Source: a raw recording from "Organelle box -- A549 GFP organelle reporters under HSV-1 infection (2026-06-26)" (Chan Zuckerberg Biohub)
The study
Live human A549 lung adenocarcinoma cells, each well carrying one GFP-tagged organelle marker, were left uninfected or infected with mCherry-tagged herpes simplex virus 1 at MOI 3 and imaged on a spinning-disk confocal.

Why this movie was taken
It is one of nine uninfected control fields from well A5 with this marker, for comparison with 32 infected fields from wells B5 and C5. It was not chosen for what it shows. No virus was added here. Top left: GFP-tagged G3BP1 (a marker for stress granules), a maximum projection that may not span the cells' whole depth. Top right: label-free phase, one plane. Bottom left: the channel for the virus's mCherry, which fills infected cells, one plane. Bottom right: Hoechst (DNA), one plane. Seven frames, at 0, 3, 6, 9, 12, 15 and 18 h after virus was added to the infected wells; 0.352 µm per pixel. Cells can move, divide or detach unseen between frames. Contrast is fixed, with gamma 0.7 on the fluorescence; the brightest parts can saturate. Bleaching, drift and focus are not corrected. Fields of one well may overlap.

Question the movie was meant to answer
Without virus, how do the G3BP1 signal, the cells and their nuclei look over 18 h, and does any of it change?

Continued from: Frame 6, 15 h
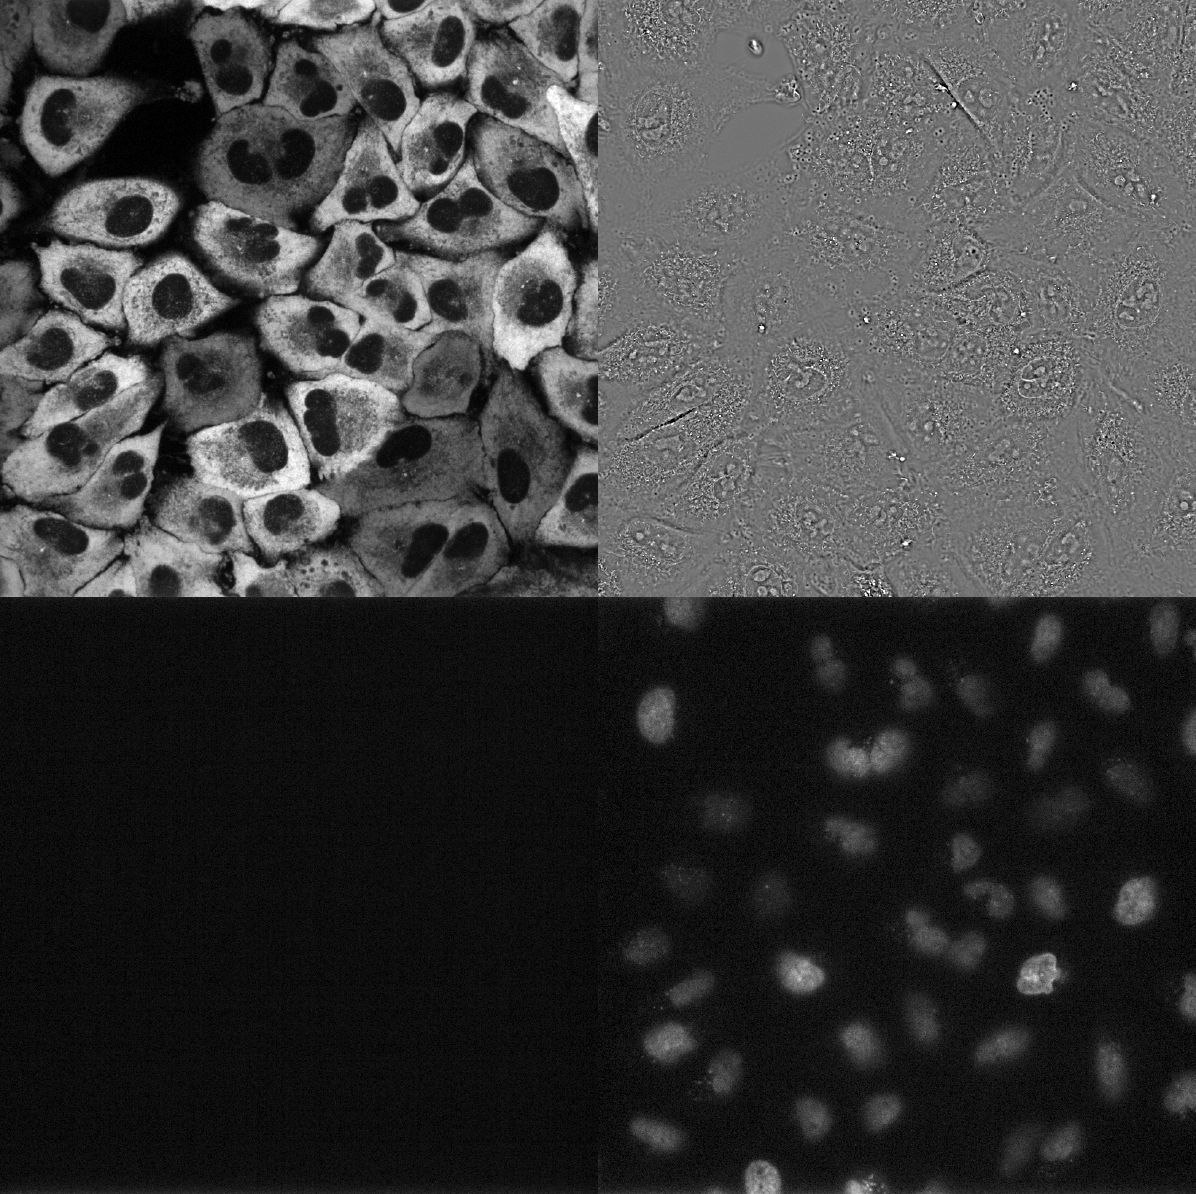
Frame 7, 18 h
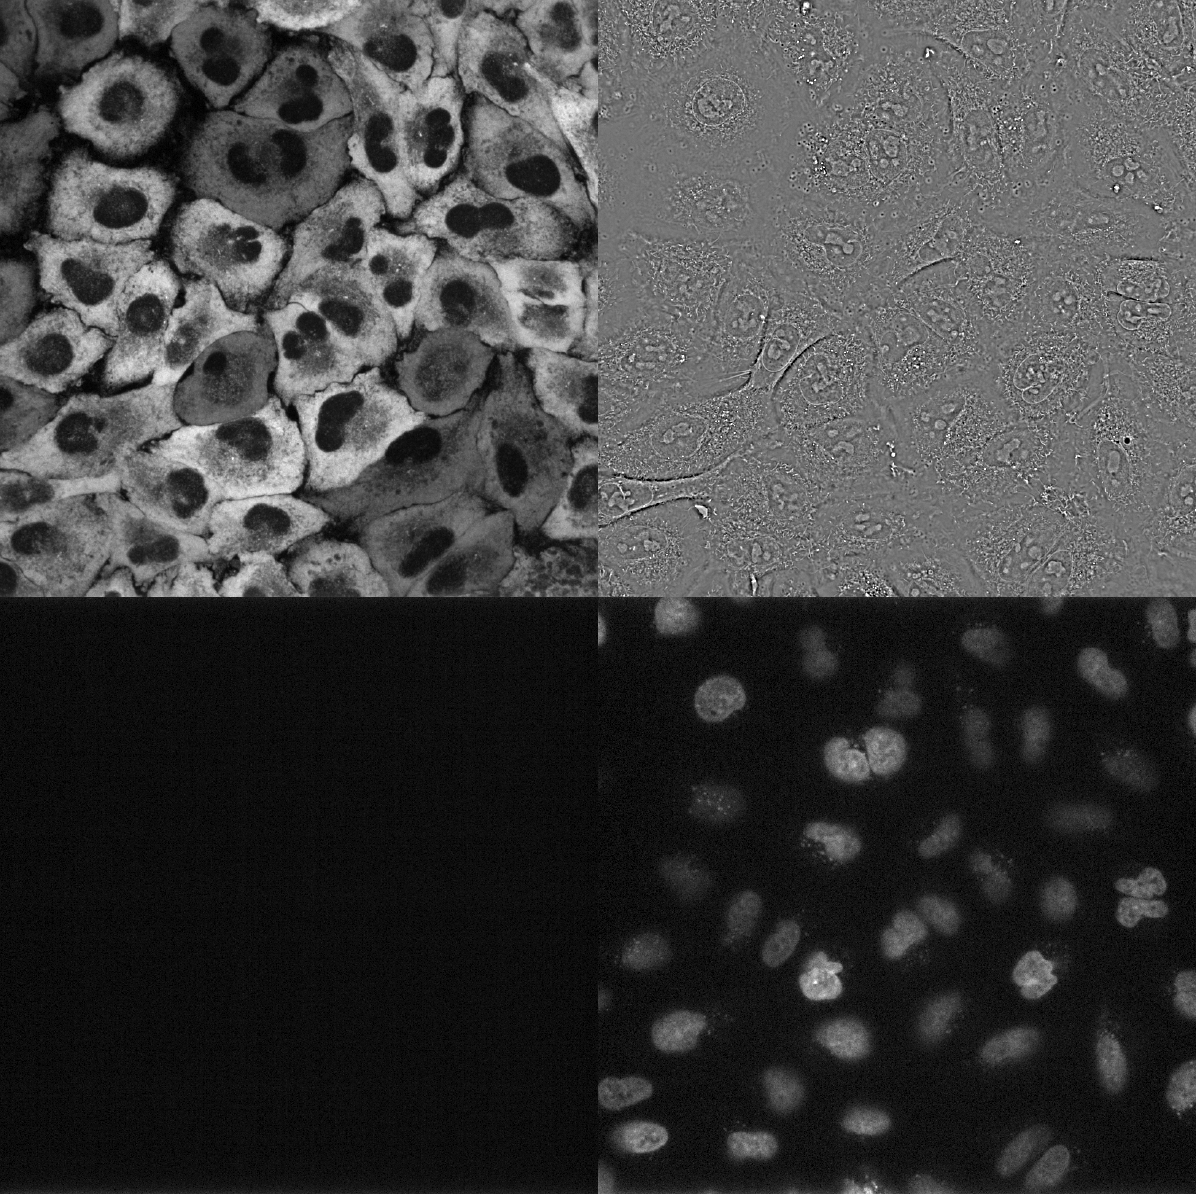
The control cells have covered nearly all of the last visible open substrate by crawling and spreading, and they keep dividing with no stress response. Phase shows thin cell margins across the upper gap; G3BP1 still looks dark there, so its projection misses these lamellae.

Two close-facing, lobed nuclei replace the single nucleus of a bright cell near the right edge, with a fresh boundary between them in phase, and two narrower cells occupy the place of one left of centre. Both pairs are probably daughters, with the divisions missed.

The dim cell right of centre remains flat, with one lobed interphase nucleus. In a second dim cell, nearer the centre of the field, G3BP1 again covers most of a sharply stained lobed nucleus, as it did at 6 and 12 h, while at 0, 3 and 15 h that nucleus excluded G3BP1 more clearly. This coming and going fits a change in the depth captured, with cytoplasm above or below the nucleus, better than G3BP1 entering the nucleus.

Over 18 h, G3BP1 stays diffuse with only occasional perinuclear dots, whose number in the field does not rise as the cells multiply. The mCherry channel stays empty and the large binucleate cell stays undivided. The changes are in crowding, shape and cell cycle, without visible stress-granule assembly.

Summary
G3BP1 is an RNA-binding protein that, from other work, condenses with untranslated mRNA into stress granules when translation initiation stalls. In these uninfected cells it stays diffuse in the cytoplasm from 0 to 18 h, so no visible granule response starts while the cells move, spread and divide. The cells begin as a broken sheet at 0 h, with about a quarter of the field bare in phase. By 6 h some have entered mitosis, where condensed chromosomes lie in cells with almost even G3BP1, as expected after nuclear envelope breakdown. At 9 h, smaller neighbours with re-formed nuclei occupy the sites of earlier mitoses, and new mitoses appear. More probable daughters are present at 12 h, though no complete division was caught. Crawling, spreading and the added daughters close the open substrate steadily, to about half its starting area by 6 h, a few per cent of the field by 15 h and almost none at 18 h. Visible nuclei rise from under 30 to over 40, mostly between 6 and 12 h, probably through division plus some migration into the field. Many nuclei remain lobed or paired.

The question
The movie answers the question clearly for large, lasting changes and partly for subtle ones. Without virus, G3BP1 stays diffuse and mostly outside interphase nuclei, with occasional perinuclear dots (about 35 to 50 in the field at every time, while cells multiply) but no cell filled with granules. It spreads through mitotic cells at 6 and 9 h. Cells become crowded, and lobed nuclei persist without obvious nuclear destruction. The mCherry channel stays empty throughout. The same marker and settings can show a response: in two infected fields of this experiment some cells hold dozens of bright G3BP1 granules by 6 h, and the dots in the field rise to well over 100. Two further control fields show no such rise. Granules that formed and dissolved within a 3 h gap, or very small ones, would still be missed. Depth sampling and some saturation prevent firm conclusions about G3BP1 amount.

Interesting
The uppermost cell with two uneven chromosome masses at 6 h is probably parent to two cells with lobed nuclei at 9 h, and neighbours in matching positions are still lobed at 15 and 18 h. Faulty segregation or uneven envelope reassembly could set lasting nuclear shape. Confidence is moderate; imaging labelled histone and lamin every few minutes would test it.

The large binucleate cell stays undivided for 18 h, while a cell with a double-lobed nucleus was probably replaced by two daughters by 9 h. In A549 cells, failed cytokinesis can activate p53 through the PIDDosome and extra centrosomes (PMC5287111), although other work found that binucleate normal cells cycle when drug damage is avoided (PMC554097). An arrest is possible, but with one cell and 18 h this is a guess. Longer tracking with a FUCCI reporter and p21 staining would distinguish arrest from a long cycle.

The perinuclear G3BP1 dots are present from the start. A centrosome would explain their place, but the mitotic cells show no bright pair of dots at the spindle poles, and some interphase cells hold several, so that reading is weak. A pericentrin co-stain would settle it.

Small Hoechst specks surround several nuclei, clearly at 18 h and in some cells from 0 h. They do not coincide with the G3BP1 dots more than chance. They could be mitochondrial DNA, dye in lysosomes, micronuclei or mycoplasma. Their presence is fairly certain, their identity unknown. Mitochondrial and lysosomal markers, lamin staining and mycoplasma PCR would separate these.

